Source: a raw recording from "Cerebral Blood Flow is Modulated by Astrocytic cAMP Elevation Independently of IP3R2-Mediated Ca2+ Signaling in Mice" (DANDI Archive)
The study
Astrocytes wrap the brain's blood vessels. The authors ask whether a rise in astrocyte cAMP changes vessel diameter in mouse cortex, and whether that needs calcium release through the IP3 receptor type 2. bPAC, a bacterial enzyme that makes cAMP under blue light, was expressed in cortical astrocytes by AAV.

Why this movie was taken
It is one of many recordings of astrocyte cAMP, astrocyte calcium or labelled plasma, in awake or anaesthetised mice, with control mice, IP3R2 knockouts, startle and whisker stimulation for comparison. Here an awake female bPAC mouse (C57BL/6j, 11 weeks) gets a 1 s blue pulse at 18.9-19.9 s; an even flash then is light leaking into the camera. Somatosensory cortex is seen from above by one-photon macroscope. Left: fluorescence of Pink Flamindo in astrocytes (brighter when cAMP rises); vessels are dark and single cells are not resolved. Right: smoothed change from the first 18 s (mid-grey none, white brighter, black dimmer; ±19.1%). Blood volume, movement and bleaching also alter brightness; none is corrected. The clip is an excerpt (raw frames 231-830 of 1600), four frames averaged into each, 0.8 s apart, 0-119.2 s. Scale not recorded. Not chosen for its content; may be uneventful.

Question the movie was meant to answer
Does brightness over the cortex and its vessels change after the blue pulse, and if so when, where, in which direction and for how long?

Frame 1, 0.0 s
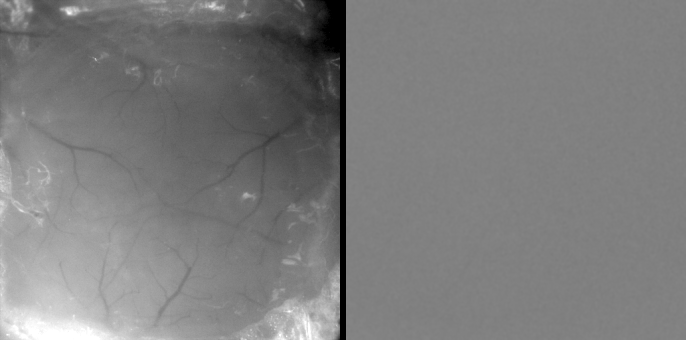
Astrocytes fill this patch of somatosensory cortex, each sending endfeet onto the walls of the arterioles, capillaries and venules that feed it. Their cAMP normally follows the balance between adenylyl cyclases, driven largely by G-protein-coupled receptors such as those for noradrenaline, and the phosphodiesterases that break it down. Here bPAC offers a way round the receptors: blue light should make cAMP directly inside astrocytes, and the question is whether that alone changes vessel diameter, by a route that may or may not need IP3R2 calcium release.

Pink Flamindo gives the cortex a diffuse glow pooled from many astrocytes, and pial vessels branch across it as dark lines because haemoglobin absorbs the light. Arteries and veins cannot be told apart with confidence. The same absorption means that extra blood could dim the tissue even while cAMP rises, so the two must be separated by timing and place.

The cortex is now at rest, about 19 s before the pulse. The change map is almost uniformly mid-grey, with no vessel pattern, so neither astrocyte cAMP nor blood volume departs detectably from its baseline average. This frame belongs to that baseline, and an awake mouse may still fluctuate through arousal or movement.

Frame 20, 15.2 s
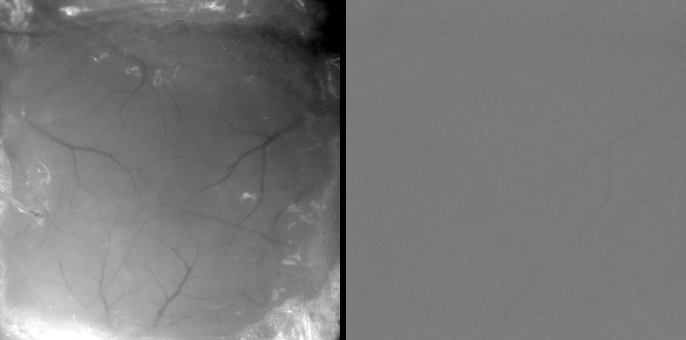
The cortex is still waiting for its pulse, but its blood supply is not quite still. The pial vessels and the tissue between them wander together around the baseline average. The largest swing comes at 2.4-4.0 s, when the vessel tree turns paler and the whole field brightens by up to 1.6% (3.2 s). Vessels and tissue then darken at 8.0 s, pale again at 10.4 s, and are faintly dark now, with the field about 0.8% dimmer than baseline. The change follows the vessel branches and has one sign along them, and the image shows no measurable sideways shift. Swings in blood content are therefore the likelier cause: when vessels lose blood, haemoglobin absorbs less light over vessel and tissue alike.

In other awake mice, slow vasomotion and changes in arousal produce such swings; which acts here is a guess. Nothing suggests a sustained rise in astrocyte cAMP. This drift of 1-2% is the background that any bPAC effect must exceed.

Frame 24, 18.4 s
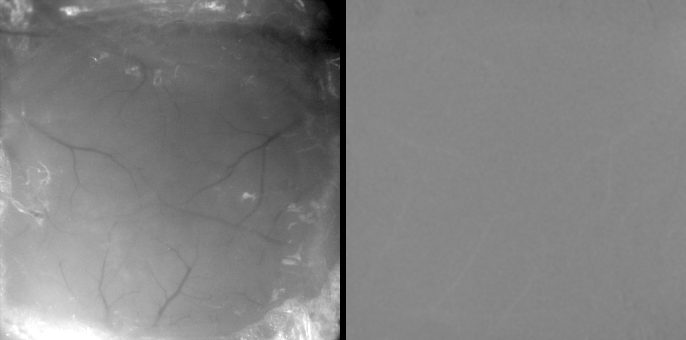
The resting swing in blood content reverses, and the cortex reaches the edge of its blue pulse slightly brighter than baseline. The field is lowest at about 16.0 s, roughly 0.9% below baseline, and climbs back through 17.6 s, so the pial vessels return to about their average blood content without any intervention.

At 18.4 s the field is about 1.0% above baseline, with the vessels, most clearly the oblique and upper branches, faintly paler than the tissue. This is probably not astrocyte cAMP: the pulse has not begun, and the joint brightening of tissue and vessels matches the earlier swing at 3.2 s in sign and is smaller in size. A small fall in blood content is the simplest reading. Leaked light is unlikely, since in other recordings of this kind, including an anaesthetised one of this mouse with an otherwise very steady baseline, the same moment shows no step.

Only a change that outlasts the pulse and exceeds these 1-2% swings could count as a response.

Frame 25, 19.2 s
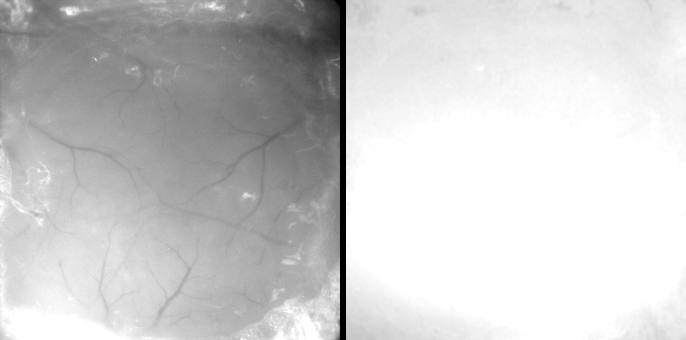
Blue light is now reaching bPAC in the cortical astrocytes, so cAMP synthesis has probably begun, but light leaking into the camera hides any Pink Flamindo response. The whole field jumps within one 0.8 s step, passing the +19.1% limit over most of the cortex and staying lower toward the margins. That broad profile ignores vessel branches, as illumination would, and cannot be read as a map of astrocyte cAMP.

In neurons, a 50 ms blue flash on bPAC drives a cAMP-gated current that peaks about 1.2 s after the light starts and falls by half in about 10 s (PMC8522238). Astrocyte cAMP could therefore go on rising briefly after the pulse ends and fade over many seconds. The pial vessels keep their layout with no obvious change in calibre, though the leak would mask a small one.

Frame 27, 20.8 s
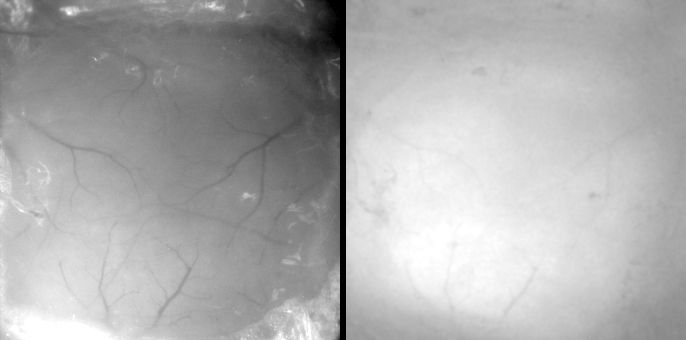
The astrocyte-rich tissue stays about 13% brighter after the blue light has ended, far beyond the resting swings of 1-2%, so the signal at 20.8 s is no longer leaked light. It is strongest beside the lower pial branches (about 18%) and weaker in upper cortex (about 10%), perhaps following AAV expression or blue-light intensity. Pial vessels and bright non-neural patches brighten less than the cortex around them, as expected if the excess comes from Pink Flamindo.

cAMP made by bPAC is the likely main cause. The fall between 20.0 and 20.8 s need not mean that cAMP is falling, because the 20.0 s average probably still holds the tail of the pulse. Photoswitching is the main rival, since Pink Flamindo derives from mApple; in R-GECO1, another mApple-based sensor, blue light raises fluorescence that then relaxes with a half-life of 0.6-0.9 s (PMC3586699). It is probably small here: blue light alone did little to Pink Flamindo in cultured cells (PMC5544736), and a control mouse given this pulse was only about 1% above baseline by the same moment.

The vessels show no clear calibre change. Their sharper contrast against brighter tissue alone does not establish dilation.

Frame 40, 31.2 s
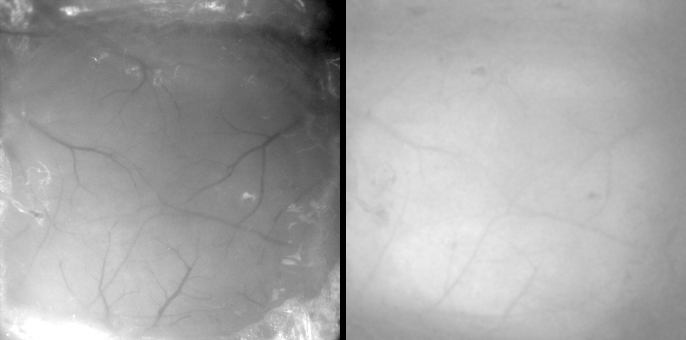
The whole pial tree fills with blood about 6-8 s after the pulse, while the astrocyte signal holds near its peak and then dips. The tissue is brightest at 24.0-24.8 s, about 15% above baseline, with weak vessel contrast. By 25.6 s the oblique branch, the lower branches and the side branches darken, and at 26.4 s nearly every branch is darkest as the field drops to about 11%. This is the fastest loss after the pulse so far, and added haemoglobin explains it better than a sudden fall in cAMP.

The long mid-cortex trunk is late: unchanged at 25.6 s, it is darkest at 28.0 s, when the others have eased. A sequence from branch to trunk argues against a focus shift and suggests different vessel types. The oblique branch is probably an arteriole and the trunk perhaps a slower-filling vein, though neither is identified. The vessels darken without measurable widening at this resolution.

The filling could follow astrocyte cAMP, or arousal by the flash, or chance. By 31.2 s contrast eases slightly, and the cortex remains about 11% above baseline, which brief photoswitching cannot explain.

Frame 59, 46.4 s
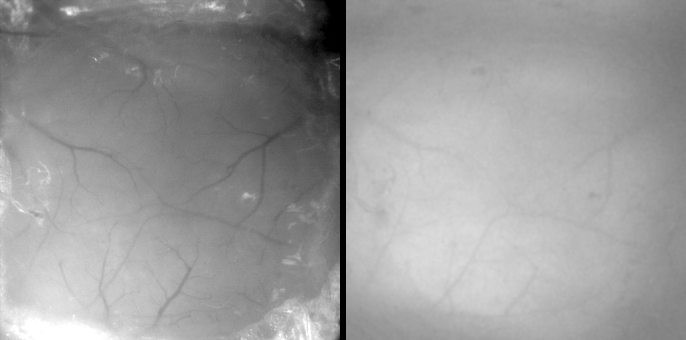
The vessels empty and refill twice while the astrocyte signal outlasts the pulse by more than 26 s. Pial branches lose much of their extra darkness by 36.8-37.6 s as the tissue brightens to about 12%, and darken again at 39.2 s as it falls to about 9%. They nearly vanish from the change map at 41.6-42.4 s, when the tissue is again near 12%, and return at 44.0 s along the oblique, upper and lower branches. The mid-cortex trunk once more comes later, at 45.6-46.4 s. This opposite movement of vessels and tissue fits haemoglobin absorption, so the brightenings need not mean new cAMP.

No second pulse drove these refillings, and they resemble the resting swings though larger, so spontaneous vasomotion or arousal probably contributes. That makes it harder to credit the filling at 26-28 s to astrocyte cAMP. The repeated delay of the trunk behind its neighbours supports the idea of two vessel types.

Beneath the swings, Pink Flamindo remains well above baseline, at about 8% now against 11% at 31.2 s. Lingering cAMP, now perhaps being cleared by phosphodiesterases, explains this better than photoswitching.

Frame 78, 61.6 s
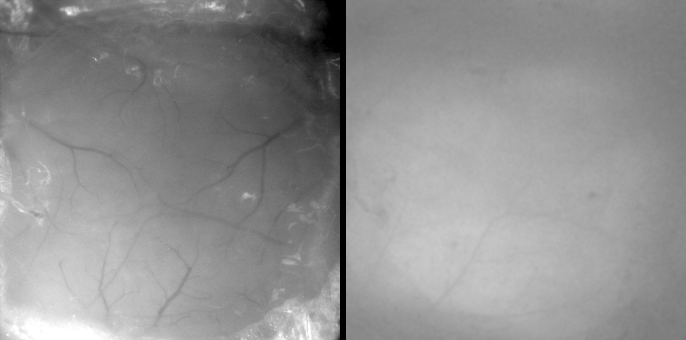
Astrocyte cAMP is probably falling slowly as bPAC activity fades and phosphodiesterases clear what it made. The Pink Flamindo excess has dropped to about 6%, under half its post-pulse maximum, about 42 s after the pulse. It is still greatest in lower cortex (about 10%), while the upper margin has come close to baseline. Bleaching could add to the decline, so its rate is not a clean measure of cAMP clearance.

Vessel blood content fluctuates on top of this decline. The upper and lower branches lose their extra darkness by 53.6 s. At 55.2 s the oblique branch darkens sharply while the tissue loses about 2% in one step, and the mid-cortex trunk follows at 56.0-57.6 s. Both ease at 59.2 s as the tissue brightens, and the oblique branch darkens again at 60.8-61.6 s as it dims. The trunk trails the oblique branch each time, so the two do not behave as one arteriolar pair. The oblique branch may be an arteriole undergoing vasomotion and the trunk a vessel downstream of the tissue. Such reversible swings do not show a lasting dilation driven by cAMP.

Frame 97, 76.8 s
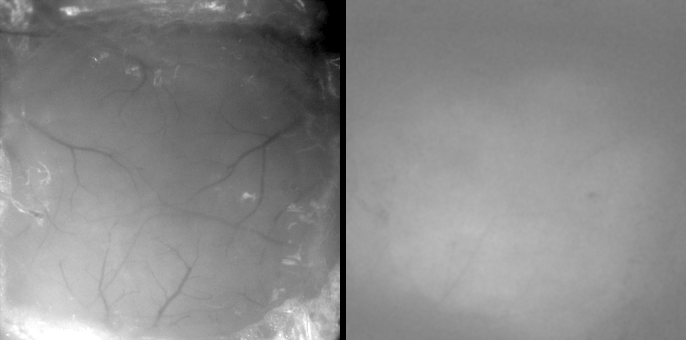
Astrocyte cAMP is probably still returning toward rest, with the Pink Flamindo excess down to about 4% of baseline about 57 s after the pulse. It persists most in lower cortex (about 7%), while the upper margin is now at or slightly below baseline. A dip below baseline would not need low cAMP, since bleaching or extra blood could cause it, and bleaching may also make the recovery look faster than it is.

The vessels keep filling and emptying with the tissue. The oblique branch loses its extra darkness at 64.0 s as the tissue brightens, regains it at 66.4-67.2 s, loses it at 68.8 s, and darkens weakly and briefly at 70.4 and 72.8-73.6 s before returning at 76.8 s, less strongly than at 61.6 s. Each dimming of the tissue, including that at 73.6-74.4 s, comes with or just after a small darkening of pial branches, so shared swings in blood content account for much of the short-term change. These reversals fit vasomotion or arousal rather than sustained dilation. The slower decline beneath them still needs falling cAMP, bleaching or both.

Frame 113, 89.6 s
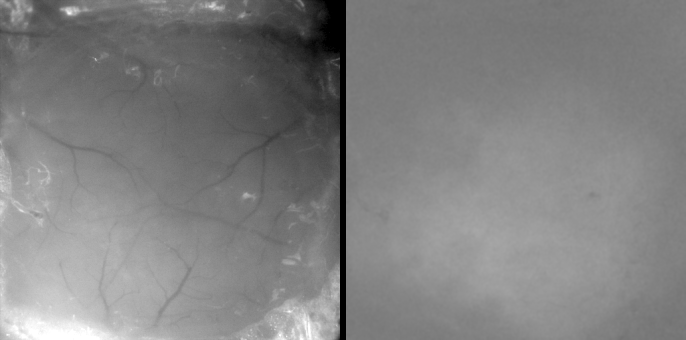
Astrocyte cAMP is probably nearing rest, but Pink Flamindo remains modestly above baseline in lower and mid-cortex, by about 2-4%, about 70 s after the pulse. Upper cortex is now slightly below baseline, where bleaching or extra blood could hide any remaining excess.

The oblique branch empties and refills once more: its extra darkness is slight at 80.0-82.4 s, strongest at 84.0-85.6 s, and weaker by 89.6 s. The mid-cortex trunk again lags, being darkest at 85.6-86.4 s. In other awake mice, vasomotion occupies about 0.05-0.25 Hz (PMC12361817). The swings in vessels and tissue here come irregularly, often about 5-6 s apart, which falls in that band, but so could arousal.

The tissue brightens to about 4.8% at 82.4 s and dims to 2.2% at 85.6 s as the oblique branch fills. This is a swing from above to below the slow decline, and the tissue is back near that trend soon after. It therefore needs no lasting store of blood, nor an abrupt loss of cAMP.

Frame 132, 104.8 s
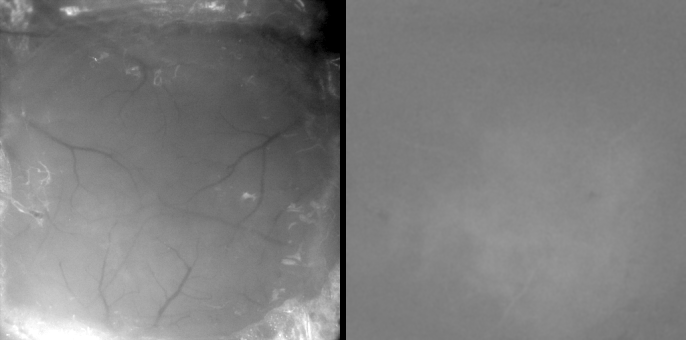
Astrocyte cAMP is probably close to rest. Pink Flamindo holds nearly steady at about 2-3% until about 94 s, then dims to about 0.5% by 98.4 s and stays there, leaving only a faint excess in lower and mid-cortex (about 1-2%) about 85 s after the pulse. The lower area that was brightest just after the pulse has fallen fastest lately, so the remaining excess is now patchy and centred farther toward mid-cortex. Bleaching still prevents a clean estimate of cAMP clearance.

The oblique branch darkens weakly once more at 96.0-98.4 s while the tissue dims, so added blood may explain part of that step. The lower branch then turns paler than the tissue, joined by upper branches from 100.0 s and clearest at 101.6-104.0 s, while the tissue no longer falls, and the pattern weakens by 104.8 s. A small loss of blood, perhaps from mild constriction, explains this paling better than movement, since the image stays in register. It is no larger than the paling before the pulse at 3.2 s, so it is within the resting range and gives no support to a lasting dilation.

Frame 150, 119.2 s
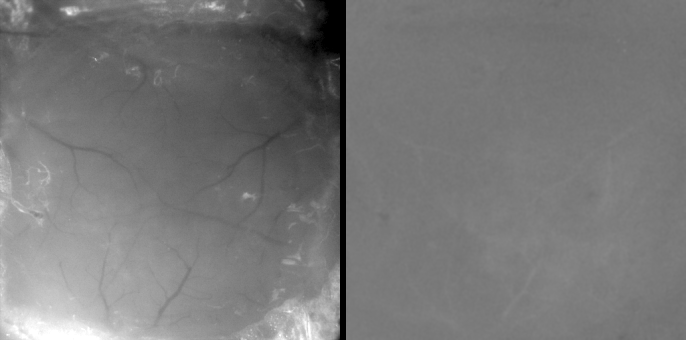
Astrocyte cAMP is probably back near rest. Averaged over the cortex, Pink Flamindo reaches its baseline at about 105-106 s, some 86 s after the pulse, and ends about 0.9% below it, with no region more than marginally above. A control mouse given the same pulse ended about 1.6% below its baseline, so bleaching of that order could hide a last small excess, and the exact end of the cAMP response cannot be read.

The pial vessels pale, recover and pale again. The lower branch is paler than the tissue at 107.2 s, less so by 114.4 s, and the branches briefly darken at 115.2 s as the field steps down by about 1%. They pale at 116.0-116.8 s, blend in at 117.6-118.4 s, and pale again at 119.2 s. Steady bleaching would not reverse, so small swings in blood, perhaps from vasomotion or arousal, are likelier.

Overall, the cortex brightened after the light for over a minute, strongest in its lower part, consistent with bPAC raising astrocyte cAMP. In the control mouse the brightening was gone within about 3 s, which makes photoswitching a minor contributor. The vessels showed reversible swings, with one larger filling at 26-28 s and no clear lasting calibre change.

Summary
Cortical astrocytes wrap the brain's vessels with endfeet, and bPAC lets blue light raise their cAMP without receptors. Before the pulse, tissue and pial vessels drifted together by 1-2%, probably with blood content (largest at 3.2 s). During the pulse, leaked light hid the tissue (19.2 s). Afterwards Pink Flamindo stayed about 13-15% above baseline, strongest in lower cortex, with a maximum at 24.0-24.8 s. It fell to half by about 55 s and reached baseline on average at about 105 s. bPAC-made cAMP, slowly cleared by phosphodiesterases, is the likely main cause. Photoswitching is probably minor, since a control mouse given the same pulse was back at baseline within about 3 s; blood absorption and bleaching shaped the rest.

Nearly the whole pial tree darkened at 25.6-26.4 s as the tissue dropped by about 4%, and a mid-cortex trunk followed at 28.0 s. The vessels emptied at 36.8-37.6 and 41.6-42.4 s, refilled from 44.0 s, and went on swinging more weakly. Haemoglobin absorption fits these reversals, and the image stayed in register.

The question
The movie answers partly. Tissue brightness clearly rises after the pulse: about 13% at 20.8 s, once the light is off, about 15% at 24.0-24.8 s, 8% at 46.4 s, 4% at 76.8 s and at or slightly below baseline from about 105 s, some 86 s after the pulse. Lower cortex rises most (about 18%), and upper cortex (about 10%) is back at baseline by 76.8 s. The vessels darken relative to tissue from 25.6 s, more than in any swing before the pulse, but this reverses and recurs, and from 100.0 s they are at times slightly pale. Part of the early contrast simply follows the brighter tissue. A transient filling or dilation about 6-9 s after the pulse is possible, but a second 1 s recording from this mouse, and an anaesthetised one with a 3 s pulse, show no matching abrupt drop, so it may be arousal or chance. No widening or sustained calibre change is evident. One control mouse is not a group comparison, and IP3R2 is not tested.

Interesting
First, the oblique branch and the mid-cortex trunk keep different time: swings in the oblique branch come slightly before those in the tissue, and swings in the trunk about 1-2 s after the branch. The same order appears in the second recording from this mouse. The branch may be an arteriole and the trunk a vein (high confidence in the order, low in vessel identity). Labelled plasma with two-photon diameter and flow measurements would test this.

Second, the astrocyte signal is larger and lasts longer in lower than upper cortex. More cAMP takes longer to clear, and expression, light dose, phosphodiesterase activity or blood volume could also differ (high confidence in the pattern, low in its cause). Mapping bPAC and sensor expression, equalising illumination and inhibiting phosphodiesterases would help separate them.

Third, the pial tree's filling at 26-28 s is the largest vascular event in the movie and comes at a plausible delay for a response to astrocyte cAMP, yet did not recur in the repeat (low confidence that bPAC caused it). Averaging many pulses, with pupil tracking, motion recording and haemoglobin reflectance imaging in bPAC and control mice, would test this.

